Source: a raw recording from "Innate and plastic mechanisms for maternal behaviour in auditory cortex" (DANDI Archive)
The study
Virgin female mice can learn to retrieve isolated, calling pups while co-housed with a mother and litter. The authors imaged calcium in excitatory or inhibitory neurons of the auditory cortex while playing pure tones, recorded pup calls, or calls morphed in tempo, to ask how much of the cortex's sensitivity to pup calls is innate and how experience with pups and oxytocin shape it.

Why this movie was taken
It is one of many recordings from females imaged at several stages of co-housing. This female began as a naive virgin, was tested for retrieval every 12 h, and is imaged here when she had just begun to retrieve. Pure tones in half-octave steps were played, but sound times are not stored. It is in vivo two-photon imaging of a calcium indicator (not named) in excitatory neurons; a cell brightens as calcium rises with firing. One grey panel; scale not recorded. The 232 frames, about 0.26 s apart, cover 59.14 s, an excerpt (raw frames 816-1049 of 1450). Each is a running mean of 3 frames (0.8 s), lightly smoothed, so brief events are blurred in time. Contrast is fixed; motion and bleaching are not corrected, so shifts of the whole picture may be movement. The picture may be rotated or mirrored. The clip was not chosen for its content and may be uneventful.

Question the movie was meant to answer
Which excitatory neurons, if any, change in calcium while tones are played at this stage, and when and how strongly?

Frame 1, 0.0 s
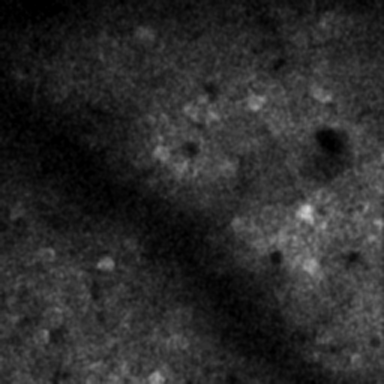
Excitatory neurons of the mouse auditory cortex fill this plane, their cell bodies set in neuropil, the mesh of dendrites and axons where they exchange synapses. Thalamic and cortical inputs bring sound information to these cells. When one fires, calcium enters through voltage-gated channels, binds the indicator and raises its fluorescence, which then decays over roughly a second or more as calcium is pumped out. In auditory cortex generally, each neuron prefers certain frequencies, neighbours are often tuned differently, and local inhibition keeps responses sparse and brief. Here the tones test which cells respond in a female that has just begun to retrieve pups, a stage when pup experience and oxytocin may be reshaping that inhibition.

At this moment the network looks mostly quiet: a few somata stand out modestly above a diffuse neuropil glow, the strongest in the patch below the round dark profile. One frame cannot separate firing from high resting calcium or strong indicator expression. Some fainter cells appear as rings, as expected when indicator is kept out of the nucleus, which suggests healthy cells. The broad dark band crossing the tissue is probably the shadow of a surface blood vessel, and the round and small dark profiles are probably vessels cut across or unlabelled cells.

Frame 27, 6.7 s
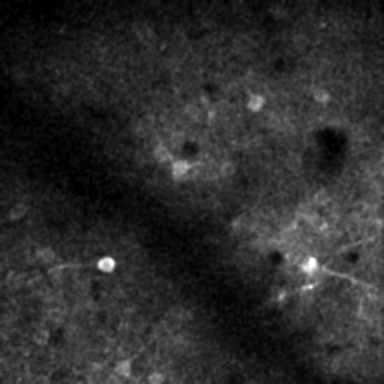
The network fires sparsely, a few neurons at a time. The strongest cell of the first frame fades into the neuropil by about 3 s, so its brightness was at least partly a decaying calcium transient rather than fixed expression. A soma at the right edge and a forked process beside the round dark profile light up together near 1 s and are dim again within about a second. At 3.3 s the neuron above and left of that profile brightens sharply with its proximal dendrites. Its dendrites have faded by 4.4 s, while its soma stays at the display ceiling, which hides any early decline; by 4.9 s it is below the ceiling and still bright, which fits faster clearance in thin processes. It is still raised now.

Between 6.2 and 6.7 s several separated neurons become active together. The two brightest lie on opposite sides of the vessel shadow, with lit processes nearby, and a third lies beside the small dark profile of the upper tissue. Calcium in dendrites probably reflects spikes spreading back from the soma, perhaps with synaptic input. Shared tone drive or spontaneous co-activity could explain the grouping; without sound times neither can be chosen. Most neighbours stay dim, arguing against whole-field movement.

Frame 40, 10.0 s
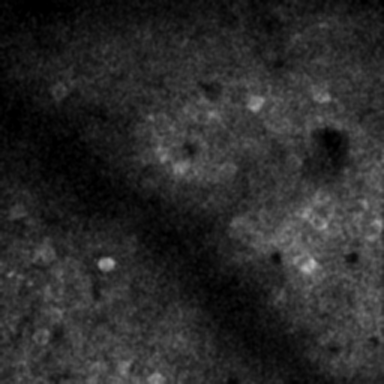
The network passes through a short cluster of activity and then falls back to quiet. As the cell below the round dark profile dims from its peak near 6.9 s, the neuron above and left of that profile, which also fired at 3.3 s, fires again: its soma jumps by 7.2 s, stays near peak at 7.7 s and is almost down by 10 s. That fast rise and slow fall suggest a brief burst followed by calcium clearance and indicator unbinding. A soma in the patch below the dark profile brightens more weakly around 7.7 s, one near the bottom edge lights with its processes at 7.2 s, and its bottom-edge neighbour rises weakly near 8.2 s. The onsets spread over about 1.4 s; the 0.8 s averaging blurs the smaller gaps.

Some lit dendrites again dim before their somata. The compact cell across the vessel shadow remains bright at 10 s. Its centre is darker than its rim as it rises at 6.7 s, catches up by 6.9 s and outshines the rim at 8.2 s, so its filled look develops during the transient. Indicator in the nucleus with a lagging signal could do this. One volley of shared input, tone-driven or spontaneous, could recruit these scattered cells, with inhibition probably limiting its length.

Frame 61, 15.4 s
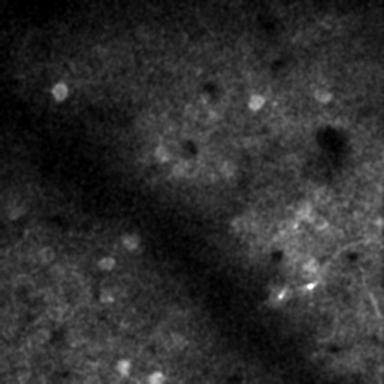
Activity now moves from cell to cell in a staggered sequence, rather than the near-synchronous group of 6.7 s. A soma at the bottom edge fires first, bright by 10.8 s and fading by 12.8 s. By 13.6 s its neighbour has fired along with a long straight dendrite, while a neuron beside the compact cell and one in the patch below the round dark profile also brighten. The first bottom-edge cell then rises again near 14.3 s, just after its neighbour's burst, so the two overlap this time. The neighbour's dendrite is dark again at 14.3 s while its soma stays bright, as expected if thin processes clear calcium first.

By 15.4 s a ringed neuron at the far upper end of the vessel shadow has fired, and thin curving processes with two intense segments have lit up in the lower part of the patch. The same segments lit at 6.7 s together with the lower patch soma, but that soma now hardly changes, so they are probably dendrites of a different neuron mostly outside this plane, though axons are possible. The compact cell has dimmed since 11.8 s, so part of its brightness was slowly clearing calcium. Successive tones or spontaneous firing could both give this sequence.

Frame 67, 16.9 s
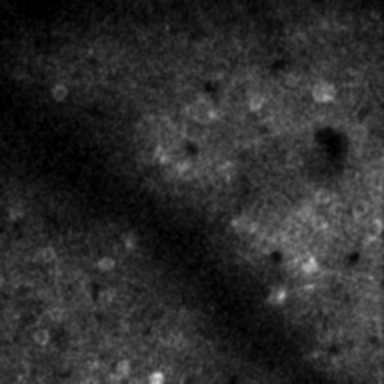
The network winds down from the 15.4 s activity as neurons clear calcium, while two cells fire again or anew. The curving processes in the patch fade first, nearly gone by 16.1 s, whereas their two intense segments stay bright to about 15.9 s and then dim steadily. The segments may clear calcium more slowly because they are thicker, with less membrane per volume, or simply started higher. Their joint decline supports a single neuron's dendrites, without proving it.

The ringed neuron at the far end of the vessel shadow falls back to a faint ring, and the neuron above and left of the round dark profile also dims, so both had fired transiently. From 16.4 s the soma directly above that profile brightens, probably a new, modest burst. One bottom-edge cell rises again, to a small peak near 16.1 s, while its neighbour fades throughout, so the first has fired again rather than merely clearing calcium slowly. Several quiet rings look sharper by 16.9 s, so a slight focus shift may contribute to the smaller changes.

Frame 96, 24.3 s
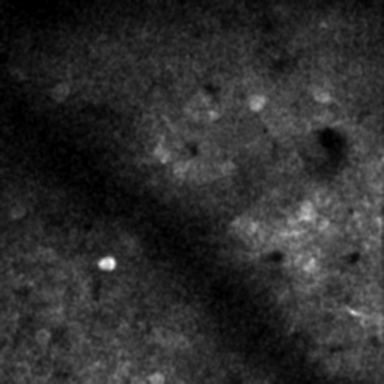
The network falls nearly quiet by 18.2 s, then a few neurons fire in turn. The neuron above and left of the round dark profile leads with two bursts: it peaks near 20.0 s, falls by about half of its rise at 20.5 to 20.7 s, and peaks again near 21.4 s. The second rise starts on leftover calcium, and the soma has returned close to a weak glow by 24.3 s. The upper soma in the patch follows the first burst closely, peaking near 20.5 s with thin processes below it. The processes are dim by 21.8 s, while the soma dips slightly and then climbs again to about 22.3 s, so it too probably kept firing rather than simply clearing calcium slowly.

The compact cell across the vessel shadow, faint at 19.5 s, rises in two steps, with a first peak near 22.3 s, a dip at 22.8 s and its brightest level at 24.1 to 24.3 s. That is repeated firing, and the swing shows its brightness is not simply high resting calcium. Also at 24.3 s, separate thin processes light in the patch and near the lower right edge, probably dendrites of cells outside this plane. Successive tones or spontaneous bursts could both produce this order.

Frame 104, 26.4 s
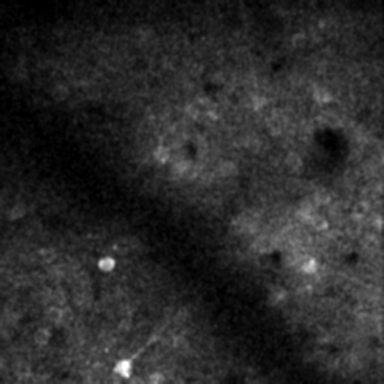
Activity passes from the cells active at 24.3 s to a different set of neurons. The thin process near the lower right edge is bright until 24.6 s, faint by 25.1 s and then lost, so it clears calcium within about a second. The neuron above and left of the round dark profile sinks nearly into the neuropil only by 26.1 s, completing a much slower somatic decay.

In the patch, the lower soma brightens from 25.1 s and peaks near 26.1 s, when a thin process running from its side is clearest, probably its dendrite carrying back-propagating spikes. A weak spot at the edge of the vessel shadow, in the place of one of the paired segments of 15.4 s, rises slightly with it. Between 25.6 and 26.4 s a bottom-edge neuron fires strongly along with a long straight dendrite, the same cell as at 13.6 s, while its neighbour stays quiet. The compact cell holds near its peak until 25.9 s and only then dims. After its 7.2 s burst it lost about half of its height in two seconds, so this plateau needs continued firing rather than slow clearance alone. Repeated firing by one cell could reflect a recurring preferred tone or spontaneous bursts.

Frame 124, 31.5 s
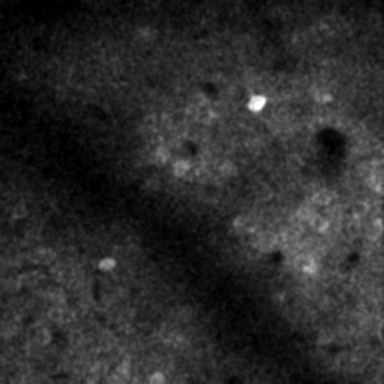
Several neurons fire in turn while earlier cells clear calcium, and one of them bursts twice. The soma above and left of the round dark profile rises from near neuropil at 27.1 s to a first peak near 29.2 s. It falls back by 30.5 s, then peaks again at about the same height at 31.2 to 31.5 s. The second rise starts before the first transient has fully cleared, so leftover calcium adds a little to its height. The cell directly above the profile barely changes, arguing against a focus shift.

Between these bursts, a neuron beside the small dark profile, across the tissue from the patch, fires strongly: it jumps from its resting glow to a peak at 30.2 s with two short processes and is mostly down by 31 s. It also fired at 6.7 s.

The bottom-edge neuron loses its dendrite by 27.1 s and most of its somatic signal by 28.2 s. Near 27.6 s the same paired segments as at 15.4 s light up, joined by a thin process, again without a rise in the lower patch soma. The compact cell rebounds to a peak at 29.2 s, from a further burst. Repeated effective tones or spontaneous firing could explain this sequence.

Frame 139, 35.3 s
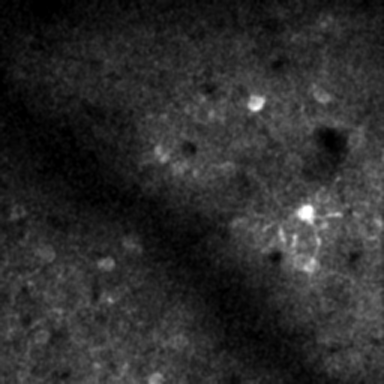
Activity passes between neurons in the patch below the round dark profile, ending in a strong burst that lights up much of one cell's dendritic tree. The lower soma fires first, bright by 32.3 s with a long process running from its side. By 33.3 s both process and soma have lost roughly half of their signal, so here the thick proximal process clears calcium about as fast as the soma.

A second soma, higher in the patch, starts to rise by 34.1 s, is bright with its processes at 34.8 s and is brightest at 35.3 s. One dendrite runs sideways and another seems to curve down toward the lower soma. The separate segments below are probably its branches dipping in and out of the plane. Their near-joint rise fits back-propagating spikes, though synaptic input may add calcium.

The neuron above and left of the dark profile falls sharply by 32.3 s, then fires again, peaking near 34.8 s. Its overlap with the patch cell could reflect shared tone drive or chance. The compact cell brightens briefly around 33.8 s, before both peaks, and shows a ring as it rises.

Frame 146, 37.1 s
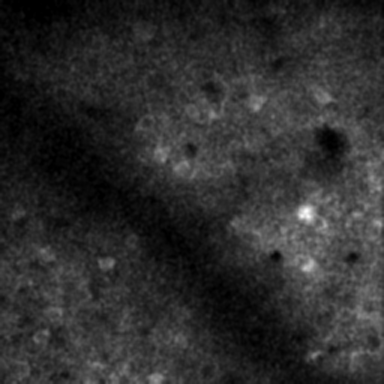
The patch neuron's burst ends, and the cell clears calcium from its dendrites well before its soma. The sideways branch and separate segments weaken by 35.6 s and are nearly gone by 35.8 s, while the soma, at the display ceiling until then, is still at more than two thirds of that level at 37.1 s. Thin dendrites have more membrane for pumping per volume, which probably explains the difference. The soma lower in the patch rises slightly to about 36 s before dimming, probably a weak burst. The neuron above and left of the round dark profile falls steadily to a weak glow, with no sign of another burst.

Neuropil in the patch and toward the right edge brightens diffusely from about 36.4 s, and the right-edge soma rises weakly with it near 36.9 s, so much of this is probably activity in axons and dendrites around that cell. At 37.1 s a horizontal process with a bright spot at its end lights up near the lower edge. It lies below the processes lit at 24.3 s, so it is a different structure that has only now become active.

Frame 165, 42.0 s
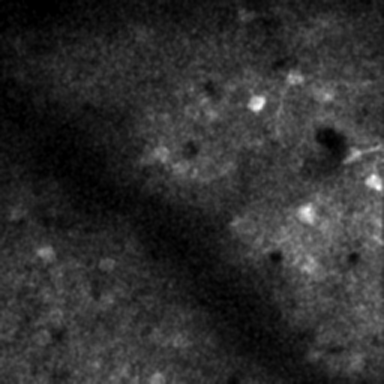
Activity moves through separate cells and ends in a new group of neurons firing together. Near the lower right edge, the processes seen at 24.3 s join the newly lit one and peak at 37.9 s, supporting renewed firing there. They are mostly faded by 38.7 s, while the bright spot at the end of the lower process decays more slowly.

The neuron above and left of the round dark profile fires twice: it is bright at 39.4 s, near its resting glow at 40.5 s, then brighter still at 41.2 s with short stubs of dendrite. Unlike at 31.5 s, it had nearly cleared the first transient, so little leftover calcium adds to the second. The upper patch neuron dims to 38.7 s and peaks near 40.3 s, just when that cell is low, so the two probably receive partly different drive.

By 42.0 s the right-edge soma, the forked process beside the dark profile and an upper soma with a thin descending dendrite have lit up, all absent at 41.2 s. The first two also lit together near 1 s, with the same shapes, so they probably share drive repeatedly or belong to one neuron. The neuropil around them brightens too. A tone-evoked or spontaneous input could recruit this region.

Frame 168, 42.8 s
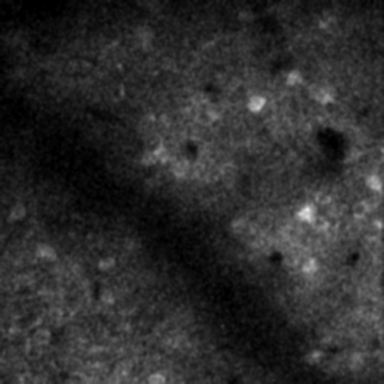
The group that lit up together at 42.0 s falls quiet over about a second, with no new strong firing. The forked process beside the round dark profile holds its signal to 42.2 s, fades by 42.5 s and is almost lost by 42.8 s. The upper soma's descending dendrite goes on a similar schedule, while that soma dims more slowly, consistent with faster calcium clearance in thin processes. The neuron above and left of the profile declines gradually after its 41.2 s burst. The upper patch neuron stays level instead of continuing to fall, probably through weak further firing.

The right-edge soma loses about half of its rise within 0.8 s of its peak. That matches its fall after 1 s and is not unusual here: the neuron above and left of the profile decayed as fast after 31 s. The neuropil around the right edge, which had brightened with these cells, returns to its usual level at the same time. Distant quiet cells and the vessel profiles change little. The 42 s event therefore looks like a real local volley, tone-evoked or spontaneous, ending by calcium clearance, and a focus shift is unlikely to explain it.

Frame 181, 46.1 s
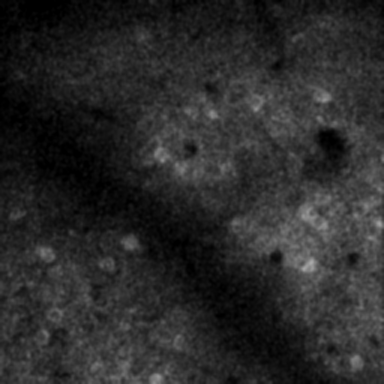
The network drifts toward rest as the neurons active around 41 to 42 s clear calcium, with one clear new burst. The right-edge soma is nearly lost in the neuropil by 43.8 s and the upper soma by 44.5 s. The neuron above and left of the round dark profile and the upper patch neuron decline more gradually, reaching faint rings by about 45 to 46 s without another rise, so neither shows sign of a new strong burst.

Across the vessel shadow, the soma beside the compact cell, which fired at 13.6 s, fires again from near-invisibility: it emerges at 43.8 s, is brightest near 44.3 s, still bright at 45.1 s, then fades to a weak glow by 46.1 s. That fast rise and slower fall fit a brief burst, tone-evoked or spontaneous. The compact cell next to it stays dim, so the two do not simply share all their input.

A soma near the lower right edge, slowly brighter since about 38 s, reaches its highest level near 45 s. A rise this slow could be weak continued firing or a gradual change of focus. Quiet cells and vessel profiles otherwise hold steady.

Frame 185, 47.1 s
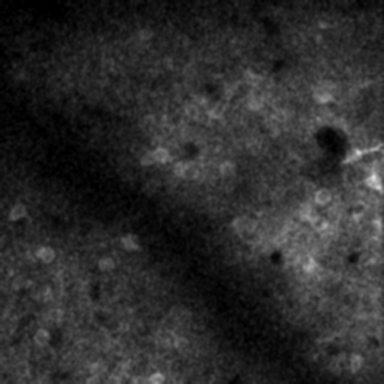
A soma near the right edge and the forked process beside the round dark profile light up together for the third time, after 1 s and 42 s. Both are barely visible at 46.6 s, strong by 46.9 s and brightest at 47.1 to 47.4 s. That ramp is about what 0.8 s averaging would make of an abrupt onset. Their shapes repeat closely, and the surrounding neuropil brightens with them as it did before, which favours a burst in this small region. The two could be parts of one neuron, or two cells with common input. The same soma also rose weakly near 31.7 and 36.9 s with little or no signal in the process, which leans toward two cells, although a weak burst might not fill a dendrite. A recurring effective tone or spontaneous firing could drive the repeats.

A quiet ring in the patch sharpens and a small dark profile partly fills at the same moment, so slight movement may add to the change. It does not carry the tissue sideways, and neither structure dims elsewhere as it would if simply swapped into view.

The upper soma and descending dendrite of the 42.0 s group do not return, so only part of that group is re-engaged.

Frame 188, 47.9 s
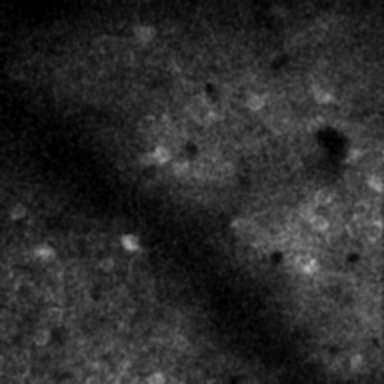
The right-edge soma and the forked process beside the round dark profile lose their signal almost as quickly as they gained it. The process starts to dim by 47.4 s and is nearly gone by 47.9 s; the soma falls over the same steps to a weak glow. Both halve in about 0.8 to 1 s, the same pace as after 1 s and 42 s, and the neuropil around them returns to its usual level by about 48 s. A repeatable decay like this fits calcium clearance after a brief burst. Rings in the patch change a little over these frames, so slight movement may modify the picture without being needed to explain it.

Across the vessel shadow, the soma at its edge is unchanged until 47.4 s, then brightens strongly by 47.9 s, about four seconds after its previous burst and before that calcium had fully cleared. It rises far more than its neighbours, so a second burst, tone-evoked or spontaneous, is likely. A soma at the far upper side of the tissue and one further out across the shadow rise modestly at about the same time.

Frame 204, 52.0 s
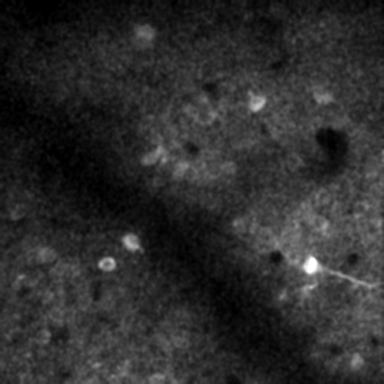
The network moves through single-cell events, then two distant neurons fire together. A thin process in the patch lights up at 48.6 s and is gone by 49.2 s, when a ringed soma left of the round dark profile peaks with a thin process of its own; that soma is nearly lost by 50.7 s. The neuron above and left of the profile then fires by 49.9 s, peaks near 50.4 s and stays partly raised through 52.0 s, probably through continued firing.

The paired segments below the lower patch soma light up from 51.5 s, before that soma. Between 51.7 and 52.0 s the lower patch soma then jumps from a weak glow to among the brightest signals yet, filling the long process at its side. The vessel profiles hold steady, so focus alone is an unlikely cause; a strong burst with back-propagating spikes fits better. Across the vessel shadow, the compact cell brightens over the same interval, beside the still-raised soma at the shadow's edge. It is a clear ring as it rises, with a centre only about 60% as bright as its rim, so its nucleus lags or holds less indicator. Shared tone drive, spontaneous co-activity or chance could explain the pairing, which was also present near 6.7 s.

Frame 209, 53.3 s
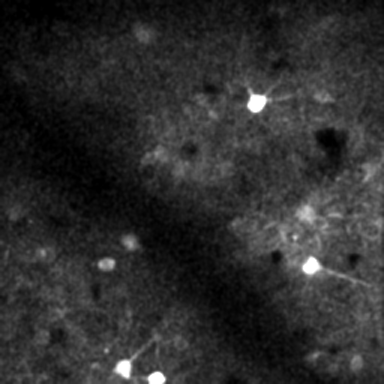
The network enters one of its strongest volleys, recruiting separated neurons within about two seconds. The lower patch soma leads the cell bodies: its side, descending and ascending dendrites are clearest at 52.2 to 52.5 s, then fade while the soma sits at the display ceiling. The paired segments that lit before it are gone by 52.5 s, when its own descending dendrite runs elsewhere, so they are probably not its branches. The compact cell peaks near 52.5 s as its dark centre fills in.

Two bottom-edge neurons emerge by 52.5 s and are very bright by 52.7 s, with thin dendrites, probably through shared excitation. The neuron above and left of the round dark profile, already raised, jumps between 52.5 and 53.0 s and shows three dendrites by 53.3 s, fitting a fresh burst on leftover calcium. The upper patch soma starts to brighten at 53.3 s with faint processes beside it, a real recruitment.

The same segments and six neurons were active between 6.2 and 8.2 s, in nearly the same order, with the second bottom-edge cell as the exception. That repeat makes shared drive more likely than chance; a recurring tone or a spontaneous sequence could both provide it.

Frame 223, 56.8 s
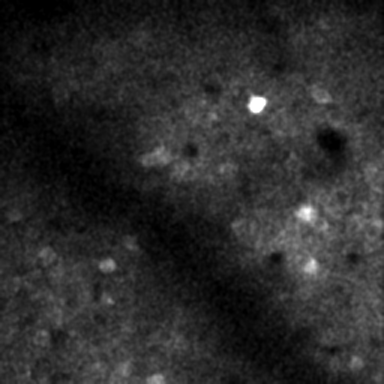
The volley reaches full strength in one more neuron and then winds down, while the neuron above and left of the round dark profile keeps firing. The upper patch soma rises sharply by 53.8 s together with a sideways branch and curved segments below it, much as at 35 s, which fits a burst with back-propagating spikes. Its dendrites are lost by 54.5 s, but its soma stays high and edges up again near 56.6 s, so weak continued firing probably adds to slow clearance.

The bottom-edge pair loses its dendrites by 53.8 s and sinks steadily to weak glows. The lower patch soma declines more gradually and rises again slightly near 55.3 s. The neuron above and left of the profile is so bright that its soma sits at the display ceiling throughout and hides further increases. Its dendrites are more telling: they dim by 55.0 s, brighten again at 55.6 s and are gone by 56.8 s, suggesting another burst. The compact cell also peaks near 55.3 s. The near-coincidence of these three cells suggests a second, smaller shared drive, tone-evoked or spontaneous.

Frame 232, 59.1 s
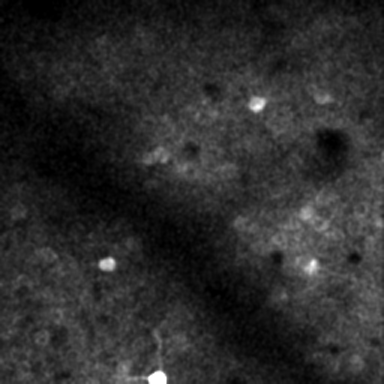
The network ends the clip with two brief volleys in different cells. First, the two intense segments below the lower patch soma light up by 57.3 s, joined by a thin process. They peak around 57.6 to 57.9 s and are almost gone by 58.9 s, while that soma stays raised and changes little. The same pair lit at 6.7, 15.4, 27.6 and 51.7 s, rising together each time and usually without a matching somatic rise, which suggests dendrites of one neuron largely outside the plane, or a local dendritic calcium entry. The ringed neuron at the far end of the vessel shadow flickers up weakly over the same time, as it fired strongly with the segments at 15.4 s.

Between 57.9 and 58.4 s the compact cell and a bottom-edge neuron then rise together. The latter goes from a ring to very bright by 58.9 s, with an ascending dendrite and a sideways process, fitting a strong burst with back-propagating spikes. Its neighbour, which fired with it at 52.7 s, stays quiet. Tone drive, spontaneous input or chance could explain the pairing. The neuron above and left of the round dark profile and the upper patch soma keep clearing calcium.

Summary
Excitatory neurons of auditory cortex receive thalamic and cortical input. Firing admits calcium, which brightens the indicator until the calcium is cleared. Over 59 s, a few cells at a time fired above a largely quiet network, with inhibition probably helping to keep activity sparse. The neuron above and left of the round dark profile was active most often, with main peaks near 4, 7.5, 20.0, 21.4, 29, 31, 35, 39.7, 41.5 and 50.4 s and sustained firing from 53 s. The compact cell across the vessel shadow fired near 7.2, 24, 29, 34, 52.5, 55.3 and 58.6 s. The upper patch neuron fired strongly at 35.3, 40.2 and 53.8 s. Two volleys stood out, at 6.2 to 8.2 s and 51.4 to 53.8 s. They shared the paired segments, the lower patch soma, the compact cell, two bottom-edge neurons, the neuron above and left of the profile and the upper patch neuron, recruited in similar order. The right-edge soma and a forked process lit together at 1.0, 42.0 and 47.1 s with the neuropil around them, so these look like repeated local bursts, with at most a small contribution from movement. Dendrites often dimmed before somata, clearest in the upper patch neuron; bright somata reached the display ceiling, which exaggerates the contrast in some bursts.

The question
The movie answers this partly. It shows which cells changed: chiefly the neuron above and left of the dark profile, both patch neurons, the bottom-edge neurons, the compact cell and the soma beside it. The frames at 24.3, 35.3, 52.7 and 59.1 s show clear rises; 18.4 and 46.1 s show quieter moments. Half-rise times were mostly 0.5 to 0.8 s, within the averaging time, and somatic signals halved in about 0.5 to 2.6 s. Strength can only be ranked by eye where somata are at the display ceiling. Onsets showed no clear common period, and without sound times tone responses cannot be separated from spontaneous firing; in mouse auditory cortex both kinds of activity contain correlated groups [PMC6737089]. One stage in one female cannot show any effect of experience.

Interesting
1. Paired segments in the patch lit together at 6.7, 15.9, 27.6, 51.7 and 57.9 s. At 15.9, 27.6 and 57.9 s no nearby soma matched them, and at 51.7 s they led the lower patch soma and were dark while it peaked. I favour dendrites of one out-of-plane neuron, with fairly high confidence that it is one structure recurring. Fast volumetric imaging with sparse labelling could find the parent soma and test whether it fires too.

2. Six neurons and the segments took part in both large volleys, about 45 s apart, in nearly the same order, although a bottom-edge cell changed place. Chance overlap is unlikely but rests on two events, so confidence is moderate. They may share a preferred tone, or belong to a spontaneously replayed group. Repeated tones with logged times, silent periods and pupil tracking would separate these.

3. The compact cell is a ring when it starts to fire and fills in afterwards: its centre was about 0.6 of its rim at 52.0 s and 1.2 by 53.5 s, with a smaller lag in most other bursts. The more frequently sampled somata showed no such lag. Indicator in the nucleus with slower calcium there could explain it, and nucleus-filled cells are known to have slower signals [PMC9699699], but one study of hippocampal neurons found no measurable delay at the nuclear envelope [PMC1950097]. Confidence in the lag is moderate, in its cause low. Faster imaging with a nuclear marker would test this.

